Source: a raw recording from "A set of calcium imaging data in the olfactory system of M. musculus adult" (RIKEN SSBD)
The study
The authors use in vivo two-photon GCaMP imaging at several levels of the mouse olfactory system (sensory neuron cell bodies, their axon terminals in glomeruli, mitral/tufted cells) to compare activity during nasal airflow and during odors at several dilutions.

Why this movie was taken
It is one recording of many in an odor series, not chosen for what it shows. The mouse is alive and tracheotomized; GCaMP3 (brighter when calcium rises) reports mitral/tufted cells, inferred to be dendrites in glomeruli. Odor: octylamine 1:100 (inferred from the file label), for 12 s, from about 55 to 67 s; stimulus times are not recorded and the onset is inferred. Artificial sniffing, one cycle per 0.6 s (inferred). Both panels show the same 429 x 24 µm strip, 0.66 µm per displayed pixel. Top: fluorescence, fixed contrast, lightly smoothed. Bottom: dF/F against the mean of 48-53 s, 4 µm blur: black no change, red +30%, yellow +80%, white +150% or more, blue -25%, cyan -50%. 264 frames, 0.106 s apart, each the mean of 3 scans, cover 48.0-75.8 s of 81 s. No motion or bleaching correction, so movement or drift can also change the colours; detector offset is not subtracted.

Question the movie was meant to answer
Does fluorescence in this strip change around the odor period or with the sniff cycle, and if so where, when and in which direction?

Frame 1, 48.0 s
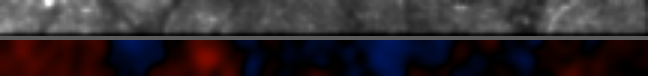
This strip most likely crosses several glomeruli of the olfactory bulb, where mitral and tufted cells spread their apical dendritic tufts. In the mouse, sensory neurons sharing one odorant receptor converge on the same glomeruli and release glutamate onto these tufts, while periglomerular and other interneurons inhibit them. Calcium enters the dendrites through synaptic receptors and voltage-gated channels, so GCaMP3 reports the balance of excitation and inhibition rather than individual spikes. Tracheotomy separates breathing from nasal airflow, so artificial sniffs set the timing of input. Airflow alone can drive some sensory neurons, and octylamine may raise calcium in some glomeruli and lower it in others.

The dendrites are now at pre-odor baseline, about 7 s before the inferred onset. Broad, rounded patches of GCaMP3-filled neuropil, separated by darker gaps, fit neighbouring glomeruli, and the small bright spots could be cell bodies or thick dendrites. The baseline is not uniform: one compact patch and the neuropil at one end of the strip sit modestly above their mean, while a few other patches sit slightly below. Neighbouring glomeruli may be at different points of spontaneous or sniff-driven activity, but one frame cannot separate this from noise or tissue movement.

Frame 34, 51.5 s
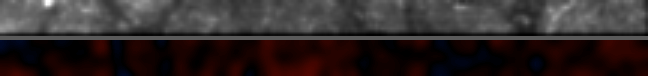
The mitral and tufted dendrites are still at pre-odor baseline, but most territories already follow a steady rhythm of about 0.6 s, the inferred sniff period. GCaMP3 swings by roughly 12% from trough to peak at the near end and by about 9% in the middle and far end, while the territory just before the far end hardly moves. The middle peaks about 0.1 s ahead of the near end. Because each territory keeps its own size and timing and the outlines barely move sideways, airflow-driven sensory input explains this better than tissue movement, although focus changes cannot be excluded. Sensory and mitral/tufted neurons lock to sniffing without odor in other mice [PMC7378796].

The wedge behaves differently. Its dendrites burst only on some sniffs, to about +20% at 49.3 s, +14% at 50.4 s and +18% at 51.0 s, roughly two cycles and then one apart. Dendrites of one glomerulus sharing receptor input could fire together like this. At 51.0 s most of the strip is high at once. The compact bright patch of 48.0 s fades by 48.6 s. Any odor response must exceed these swings or outlast them.

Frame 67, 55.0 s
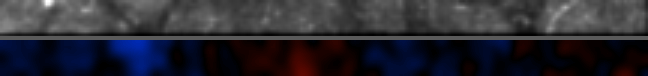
The wedge's dendrites become quieter while the other territories continue their sniff-period rhythm, before or right at the inferred odor onset. The wedge still rises briefly to about +5% at 52.2 and 52.9 s. From 53.0 s it stays at or below its mean, and its cycle average falls to about -10%, with a low near -13% at 55.0 s. Its earlier bursts on selected sniffs do not recur.

The near end and the middle do not shift to a new level. GCaMP3 at the near end cycles between about -10 and +10%, and the middle between about -5 and +7%, peaking earlier in each cycle, so single moments can make the two look opposed. The wedge's decline therefore needs no inhibition from the middle. Its dendrites are probably losing the calcium and drive of a spontaneous burst period, and the reference mean includes those bursts, which lowers the later values. Slow focus change could add a little. Because the decline starts about 2 s before the inferred onset, it cannot be credited to octylamine.

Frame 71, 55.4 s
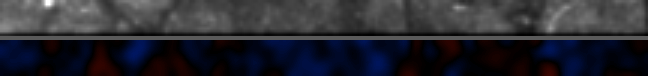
The dendrites show no odor response yet; every territory is still within its pre-odor range. GCaMP3 in the wedge recovers from about -13% to about -4% within one frame at 55.1 s and then stays near -5%, so the very lowest point was probably partly noise on top of its quieter state.

The middle goes from about +6% at 55.1 s to -3 to -4% by 55.3-55.4 s, and the near end rises to about +3% at 55.2 s and falls back. Both movements match the size and timing of the airflow rhythm seen in earlier cycles, with the middle again leading the near end, so they are the falling half of an ordinary sniff cycle rather than a new event. If odor started near 55 s, it may not yet have reached the sensory neurons, because octylamine must be drawn in by a sniff and transduction adds delay.

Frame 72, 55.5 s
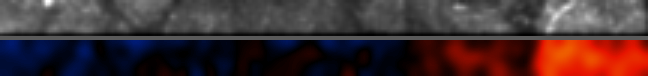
The mitral and tufted dendrites at the far end have switched on together, the first change that clearly exceeds the baseline swings. GCaMP3 there goes from near or slightly below its mean to about +35 to +50% within one 0.1 s step. The rise fills a territory at least 70 µm wide, including the thin curved process at its border, and stops sharply at the dark gap, as expected if one glomerulus receives synchronous sensory input. Glutamate probably depolarises the dendrites and opens NMDA receptors and voltage-gated calcium channels. The unmoved outlines and sharp border make a focus shift unlikely.

The adjacent territory rises more weakly, strongest away from the shared gap, so it may have its own weaker input rather than only scattered light. The wedge and middle stay near or slightly below their means, with no clear new suppression. The timing fits octylamine arriving with a sniff, but since odor onset is itself inferred, one frame cannot prove that or show whether it will last.

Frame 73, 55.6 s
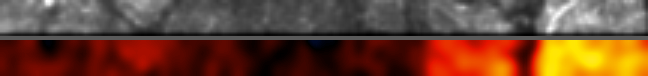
The dendrites of two neighbouring glomerular territories are now strongly active, so the response is building rather than being a one-frame flicker. In the far-end territory, GCaMP3 climbs from about +35 to +50% to roughly +70 to +100%, while the adjacent territory goes from about +10 to +20% to roughly +30 to +60%. The gap between them stays much dimmer, and the adjacent territory is now bright close to that gap and has its own clear edge toward the middle. This strengthens the case for separate sensory input rather than scattered light. The adjacent territory is probably more weakly driven or slightly later; at 0.1 s steps these look alike. GCaMP3 responds slowly, so it is probably still catching up with calcium that entered earlier.

The wedge swings from slightly below its mean to about +20%, and most other neuropil rises faintly. This resembles the strip-wide brightening at 51.0 s, so shared airflow drive, out-of-focus light or a small focus shift remain possible. No territory shows clear suppression.

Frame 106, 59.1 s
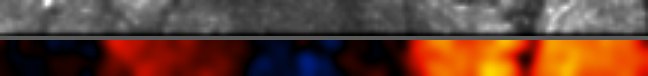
Octylamine now drives the dendrites in bursts, one per sniff, and the bursts shrink at different rates in different glomeruli. The far-end territory peaks at about +120% at 56.2-56.5 s and its cycle average falls from about +113% to +61% by 59 s. The adjacent territory peaks near +86% at 56.4 s and falls less, from about +74% to +62%, so the two are now similar on average. Both still swing by roughly 20-30% every 0.6 s, and 59.1 s is a trough, so their level near +50% there understates the sustained response. Receptor adaptation or inhibition of sensory terminals and tufts could cause the uneven decline.

The wedge answers the first two odor sniffs with about +80% and +75% within its own borders, which makes its rise at 55.6 s a real response. It fades to about +20% and then bursts again to about +50% at 58.8 s. The near end also responds repeatedly, with peaks near +30% through 58.2 s.

The middle averages only about 3% below its mean from 56.6 s, but its airflow rhythm drops to about half, from 10% to 5%. Weaker sensory input or inhibition could do this.

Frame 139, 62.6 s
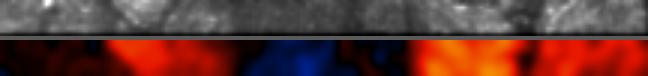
The dendrites keep responding sniff by sniff while odor is presumably still present, and the balance between glomeruli shifts gradually. Averaged over each cycle, GCaMP3 in the far-end territory declines from about +61% to +41%, while the adjacent territory eases only from about +62% to +52% and so becomes the stronger. Both swing by about 20-30% within each 0.6 s cycle, so the low far-end values at 61.4 and 62.6 s are troughs and not a step to a new plateau. Loss of odor or uniform bleaching would not readily explain the split; receptor-specific adaptation or local inhibition of sensory terminals could.

The wedge keeps varying from sniff to sniff, with bursts of about +35% at 60.6 s and +41% at 62.5 s and weaker ones between them. Across its inner gap, another territory holds a steadier +15 to +25%, so it probably belongs to a different glomerulus.

The near end still pulses, with peaks falling from about +20% to +14%. The middle stays about 3% below its mean and keeps its weakened rhythm, which fits modest suppression of airflow-driven activity; its cause is not visible.

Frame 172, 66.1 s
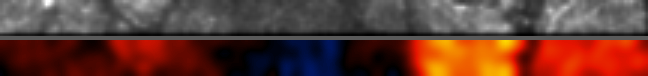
The odor-driven dendrites have settled into a nearly steady pattern of one calcium burst per sniff. The adjacent territory cycles between about +40 and +68%, with its cycle average creeping from about +49% to +55%. The far end cycles between about +22 and +52% and its average slips from about +40% to +34%. The adjacent low at 63.2 s and high at 64.9 s are therefore different points of the cycle, and the true recovery is small. The two glomeruli still diverge, so bleaching or a shared loss of odor cannot explain both; receptor-specific adaptation or local inhibition could.

The wedge is now weak, with occasional bursts of about +20 to +25% at 63.5, 65.4 and 66.1 s. The neuropil across its inner gap pulses between about +7 and +21% and is highest when the near end and adjacent territory are lowest. Delayed excitation or inhibition tied to each sniff could produce this opposite timing, and a confined, repeated reversal is hard to obtain from movement of the whole tissue.

The near end pulses around its mean. The middle remains about 3% low with its rhythm still about half its pre-odor size.

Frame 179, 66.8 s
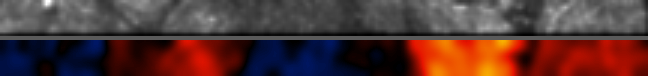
The active dendrites go through one complete sniff cycle just before the inferred odor end, on top of an unchanged odor-period elevation. GCaMP3 in the adjacent territory is at a trough of about +43% at 66.2-66.3 s, climbs to about +71% at 66.5 s and is back at +46% by 66.8 s. The far end goes from about +20% to +45% and back, slightly ahead of its neighbour. The near end moves with them, from about -6 to +10%. The neuropil across the wedge's inner gap does the opposite, highest at 66.3 s and 66.8 s.

This is the same 0.6 s rhythm that has run since odor onset. The swing in the adjacent territory is about eight times its pre-odor swing, and it stops at the glomerular borders while the outlines stay in place, so sniff-driven odor input explains most of it. Small focus changes with airflow could add a few percent. The fall is brisk for GCaMP3, but the signal decays only part of the way between sniffs. The middle stays about 3-5% below its mean.

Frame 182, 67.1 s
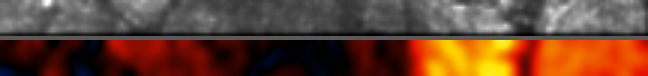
The dendrites are in the rising half of another sniff cycle, with no sign yet that the odor response is ending at the inferred offset near 67 s. GCaMP3 in the far-end territory climbs first, from about +20% at 66.8 s to +40 to +46% at 67.0-67.1 s. The adjacent territory stays near +46% until 66.9 s and then reaches about +66%. The far end led at odor onset too, so its glomerulus seems to receive input slightly earlier in each sniff, or to convert it into dendritic calcium faster.

The neuropil across the wedge's inner gap again runs opposite, falling from about +24% at 66.9 s to +10% at 67.1 s, while the wedge reaches about +19%. Inhibition or delayed input within each sniff could produce this. The near end and the middle return to about their means, the high point of their own weaker airflow rhythm; for the middle, this brief return does not undo its low average over the odor period.

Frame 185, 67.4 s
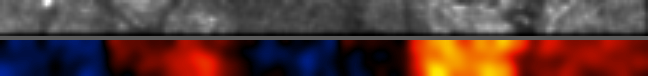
The far-end dendrites fall through the usual second half of a sniff cycle, but those of the adjacent territory no longer fall as far as they did. GCaMP3 in the far end declines from about +46% to +19%, close to its recent troughs. The adjacent territory eases only from about +66% to +58%, whereas its previous troughs were near +43 to +46%. Calcium there is thus being held up between sniffs. Sensory input that no longer shuts off between sniffs, or reduced inhibition after each burst, could do this; either would be an early sign that the odor-period pattern is changing.

The neuropil across the wedge's inner gap climbs in opposition again, from about +9% at 67.2 s to +22% on average at 67.4 s and somewhat more at its bright centre. This is its usual place in the cycle and only slightly above its recent peaks. The near end falls to about -6% and the middle to about -5%, both in their normal trough, so neither tells of a new inhibition.

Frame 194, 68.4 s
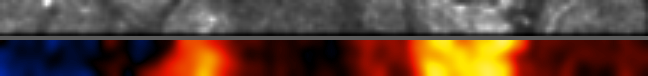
The dendrites are leaving the odor-period pattern about a second after the inferred offset, and neighbouring glomeruli do so in opposite directions. GCaMP3 in the far-end territory makes one weaker burst, about +30% at 67.7-67.8 s, then a remnant of about +12% at 68.3 s. That is the decline expected when odor-laden sniffs stop and calcium clears. The wedge fades with it to about its mean.

The adjacent territory does not follow. It bursts to about +83% at 67.8 s and +77% at 68.4 s, with a trough near +53% between them, so its drive outlasts the far end's. The focal neuropil across the wedge's inner gap rises from about +25% to +46%, and to +60% or more at its centre, by 68.1 s, and stays high. This resembles an off response: release from odor-driven inhibition, or delayed sensory input, could cause it. Some neurons around glomeruli are known to respond at odor offset [PMC3578271]. The narrow territory on the adjacent territory's middle-facing side begins to rise, to about +17% at 68.4 s. The near end sinks below its mean, to about -10% at 68.1 s, perhaps an after-effect of its earlier activation.

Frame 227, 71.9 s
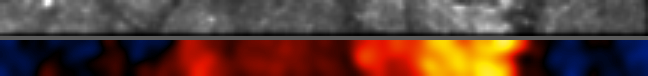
The glomerular territories are not shutting off together, and the strongest one has changed its mode of activity. After a last burst at 68.4 s, dendrites of the adjacent territory settle near +56 to +60% at 68.6-69.4 s and then climb to about +70%. Their sniff-locked swing shrinks from about 25% to only a few percent at the same brightness. Calcium entry therefore continues well beyond GCaMP3 decay, but it is no longer gated by each sniff. Tonic sensory input, for example from odor retained in the mucus, or self-sustained dendritic and circuit activity fits better than fresh odor drawn in by every sniff. Prolonged and non-rhythmic glutamate input to mitral/tufted dendrites is known [PMC8059884].

Far-end dendrites pass below their mean by 68.6 s and stay about 5% low, keeping only a weak airflow rhythm. The focal neuropil fades from about +42% to +19%, still peaking opposite to the near end. The narrow territory climbs unevenly from about +17% to +32%.

The middle rises to about +8% on average and its airflow rhythm regains its pre-odor size near 9%, consistent with release from odor-period suppression. The near end stays about 8% below its mean.

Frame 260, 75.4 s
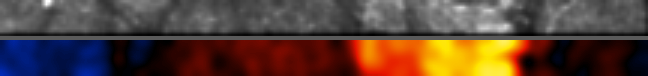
The mitral and tufted dendrites have not returned to their pre-odor state more than 8 s after the inferred odor end. GCaMP3 in the adjacent territory still edges up, from about +70% to a cycle average of +75 to +79%, with only small swings. The narrow territory on its middle-facing side rises from about +32% to a peak near +62% at 73.8 s, drops to about +33% at 74.5 s and recovers to about +45%. Its slow wave is not shared by its neighbours, so it probably has its own drive and is not lit by scattered light. Calcium entry must continue in both; residual octylamine acting tonically or persistent network activity could sustain it.

The focal neuropil fades from about +19% to +8%, with its pulses still opposite to the near end's. The middle averages about +10%, with its airflow rhythm at full size, so its suppression has lifted and slightly overshot. The far end recovers from about -7% to its mean, so its undershoot was shallow and short. The near end goes on cycling between about -12 and +2%, without a further decline.

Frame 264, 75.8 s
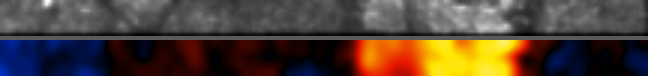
Dendrites in the adjacent and narrow territories are still active almost 9 s after the inferred odor end, while the rest of the strip has gone back to the weak airflow rhythm. GCaMP3 holds near +72 to +79% in the adjacent territory and +45 to +48% in the narrow one, with little change across the cycle. Continued, largely tonic calcium entry remains the likely cause, but the movie ends before any recovery.

The near end rises from about -10% to its mean by 75.6 s and falls back to -8%. The wedge peaks with it at about +9%, as the neuropil across its inner gap dips to about -2%. The middle peaks earlier, near +15% at 75.5 s, and is at about +2% by the end. The middle led the near end in the same way before odor, so the airflow timing of these two glomeruli has survived the stimulus. The inner-gap neuropil, which pulsed with the near end before odor, still pulses against it, so that change in timing has outlasted the odor.

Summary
Sensory neurons sharing an odorant receptor excite mitral and tufted dendrites within a glomerulus, while interneurons restrain both; GCaMP3 follows the resulting dendritic calcium. From 48 to 55.4 s most territories show a weak rhythm of 0.60 s, about 10% from trough to peak, which fits airflow-driven input. At 55.5 s the far-end territory switches on within one 0.1 s step, and the adjacent territory, the wedge and the near end follow. They peak at about +120%, +86%, +80% and +35% between 55.8 and 56.5 s. The response then comes as one burst per sniff. The far end declines steadily, the adjacent territory settles near +55%, the wedge bursts on some sniffs and the near end fades. In the middle, the airflow rhythm halves and the mean falls about 3%. After the inferred offset near 67 s, the far end is at baseline by 68.6 s. Focal neuropil across the wedge's inner gap rises to about +46% (+60% or more at its centre), then fades. The adjacent territory loses its sniff rhythm but climbs to +75 to +79%, and a narrow neighbour reaches about +62% and ends near +47% at 75.8 s, so recovery is not seen.

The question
Yes, fluorescence changes both around the odor period and with the sniff cycle. Calcium rises first at the far end (55.5 s), then in the adjacent territory, wedge and near end. Cycle averages show the adjacent territory overtaking the far end at about 59-60 s. The sniff-period swing grows from about 3 to 25% in the adjacent territory and from 9 to 26-29% in the far end, and shrinks again by 69 s although the adjacent territory is then at least as bright. It is confined by glomerular borders, with sideways motion in the cycle below 0.1 µm, so it is mostly neural; focus itself was not measured. Decreases are small: the middle's damped rhythm and 3% dip, a far-end undershoot of about 5% and a near-end undershoot of about 8%. Three other trials of the same odor repeat the order, the damping and the late rises. The link to octylamine still rests on inferred timing, without a blank-air trial.

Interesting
1. The adjacent territory outlasts its initially stronger neighbour, and its late calcium is tonic. Odor inhaled afresh with each sniff should keep the rhythm, so retained odor acting steadily or self-sustained circuit activity is more likely. I am confident of the persistence and lost rhythm, not of the cause. Longer recordings, odor measured at the nose and imaging of sensory terminals in the same glomeruli would separate these.

2. The focal neuropil switches sides of the cycle. It pulses with the near end before odor, opposite to it late in the odor and afterwards, and it rises strongly at offset; the narrow territory rises later still. Release from inhibition or delayed input could explain this. I am confident of the timing because the trials agree. Varied odor durations and local GABA-receptor block would test the mechanism.

3. The middle's airflow rhythm halves during odor and recovers afterwards. Lateral inhibition is one explanation; weaker sensory input is another, and elsewhere suppressed mitral/tufted calcium nearly always accompanied reduced glutamate input [PMC8059884]. Imaging sensory terminals of this glomerulus during airflow with and without octylamine would decide.

